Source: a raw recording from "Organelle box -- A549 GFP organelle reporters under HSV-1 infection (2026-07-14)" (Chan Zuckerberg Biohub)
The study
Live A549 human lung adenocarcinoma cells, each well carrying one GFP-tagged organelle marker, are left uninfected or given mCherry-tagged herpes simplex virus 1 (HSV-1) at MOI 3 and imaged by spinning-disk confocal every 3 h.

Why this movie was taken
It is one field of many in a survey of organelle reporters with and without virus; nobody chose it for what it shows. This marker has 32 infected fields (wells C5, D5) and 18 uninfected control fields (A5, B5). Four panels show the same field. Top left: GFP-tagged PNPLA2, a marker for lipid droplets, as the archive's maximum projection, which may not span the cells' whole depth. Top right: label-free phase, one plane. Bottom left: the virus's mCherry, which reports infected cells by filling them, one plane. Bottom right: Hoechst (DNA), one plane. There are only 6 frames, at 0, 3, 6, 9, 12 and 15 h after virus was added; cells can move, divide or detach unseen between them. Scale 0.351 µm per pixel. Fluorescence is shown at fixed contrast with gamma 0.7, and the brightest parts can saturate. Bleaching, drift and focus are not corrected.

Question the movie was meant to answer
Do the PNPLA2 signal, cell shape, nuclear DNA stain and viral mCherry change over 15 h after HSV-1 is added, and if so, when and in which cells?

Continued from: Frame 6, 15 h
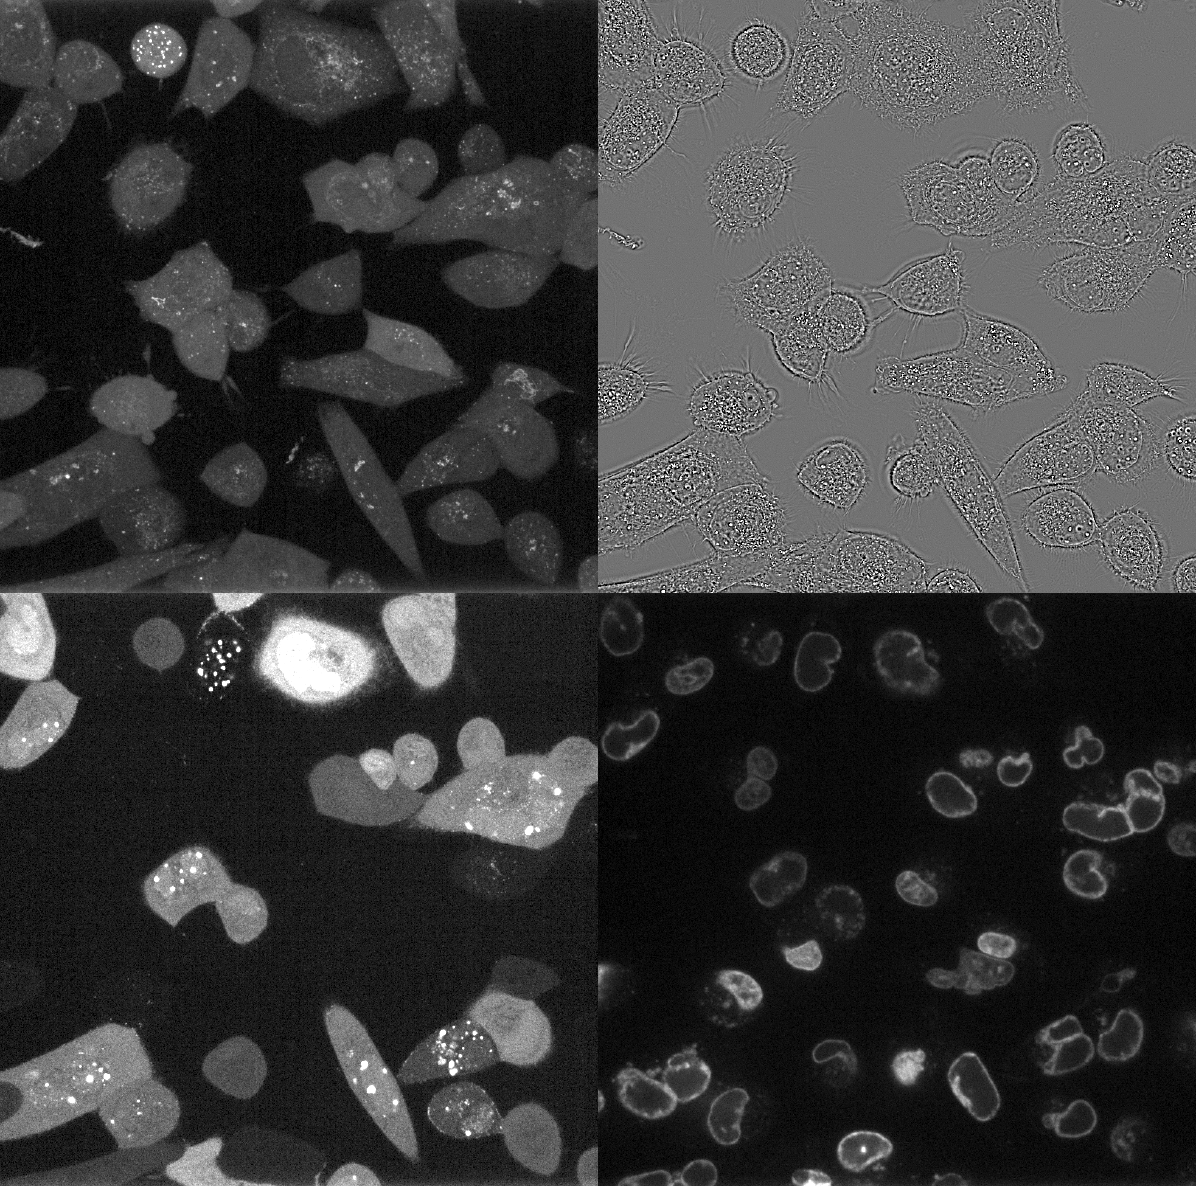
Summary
HSV-1 appears to remake the nuclei of these A549 cells for replication, with each cell on its own schedule. mCherry was undetectable at 0 and 3 h, filled a minority of cells at 6 h, rose steeply by 9 h and reached most cells by 12 h. DNA stain gave way to bright rims around dim interiors from 6 h and more widely by 9–15 h, consistent with replication compartments displacing host chromatin. Reporter dots appeared at one hollowed nucleus at 6 h, over several by 9 h, and were large in many by 15 h, probably as viral protein accumulated. Two neighbours near the right edge probably fused between 6 and 9 h.

PNPLA2, a lipase with droplet and cytosolic pools, stayed punctate in many cells, with cell-to-cell rearrangements. Cells retracted from 3 h, shrinking the sheet from about 72% to 43% of the field by 12 h, though some re-spread or elongated. Most infected cells remained attached at 15 h, without obvious lysis.

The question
Largely yes. mCherry rises from a few cells at 6 h to most by 12–15 h. Strongly hollowed nuclei (interior less than half as bright as the rim) go from none at 0 and 3 h to 6 of 42 at 6 h and 22 of 37 at 15 h; none appeared in three uninfected fields. Some hollow before reporter is detectable, but by 15 h nearly all hollowed nuclei are in mCherry-positive cells. Cell shape changes too: by 15 h this and two other infected fields lost 39–53% of their cover, while uninfected fields kept or gained cover. Retraction is therefore associated with virus exposure, and three cells here rounded while dark and became mCherry-positive later. Unequal well handling cannot be fully excluded. PNPLA2 shows no clear infection response: diffuse signal dims about as much in two uninfected fields measured, so that is probably bleaching or other imaging loss, and the punctate share falls by about 24% in infected fields against 8–26% in uninfected ones. In astrocytes HSV-1 raised droplet number about fourfold by 8 h (PMC8280141); nothing like that appears here, although this lipase is not a lipid stain.

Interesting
1. The cell left of the brightest one carries nuclear mCherry dots from 9 to 15 h with almost no cytoplasmic filling, whereas the lower-right dotted cell filled after its dots formed. A capsid-fused reporter, stalled late expression or a variant virus could explain this; tagged VP26 can also form nuclear aggregates, often without capsids (PMC3432071). The pattern is clear, its cause uncertain. Check the reporter's construct, then stain ICP8 and VP5 with mCherry.

2. PNPLA2 forms streaks at 9 h in the paired-nucleus cell, which had just formed from two separate cells, then clumps at 12–15 h. Fusion may have remodelled microtubules or ER along which droplets or lipase align. I am fairly confident of the fusion and unsure what the streaks are. Image faster with a membrane marker, a neutral-lipid dye and a tubulin or ER marker, with and without nocodazole.

3. The dark central trio and a few other cells keep textured nuclei at 15 h: 7–10 of 37 nuclei here lack clear mCherry, but only 1–5 of 62 in two other infected fields. Overall that is near the roughly 5% expected uninfected at MOI 3, so local uneven dose or delayed entry is more likely than general resistance; confidence is low. Count many fields, stain ICP4 and incoming genomes, and track sister cells.

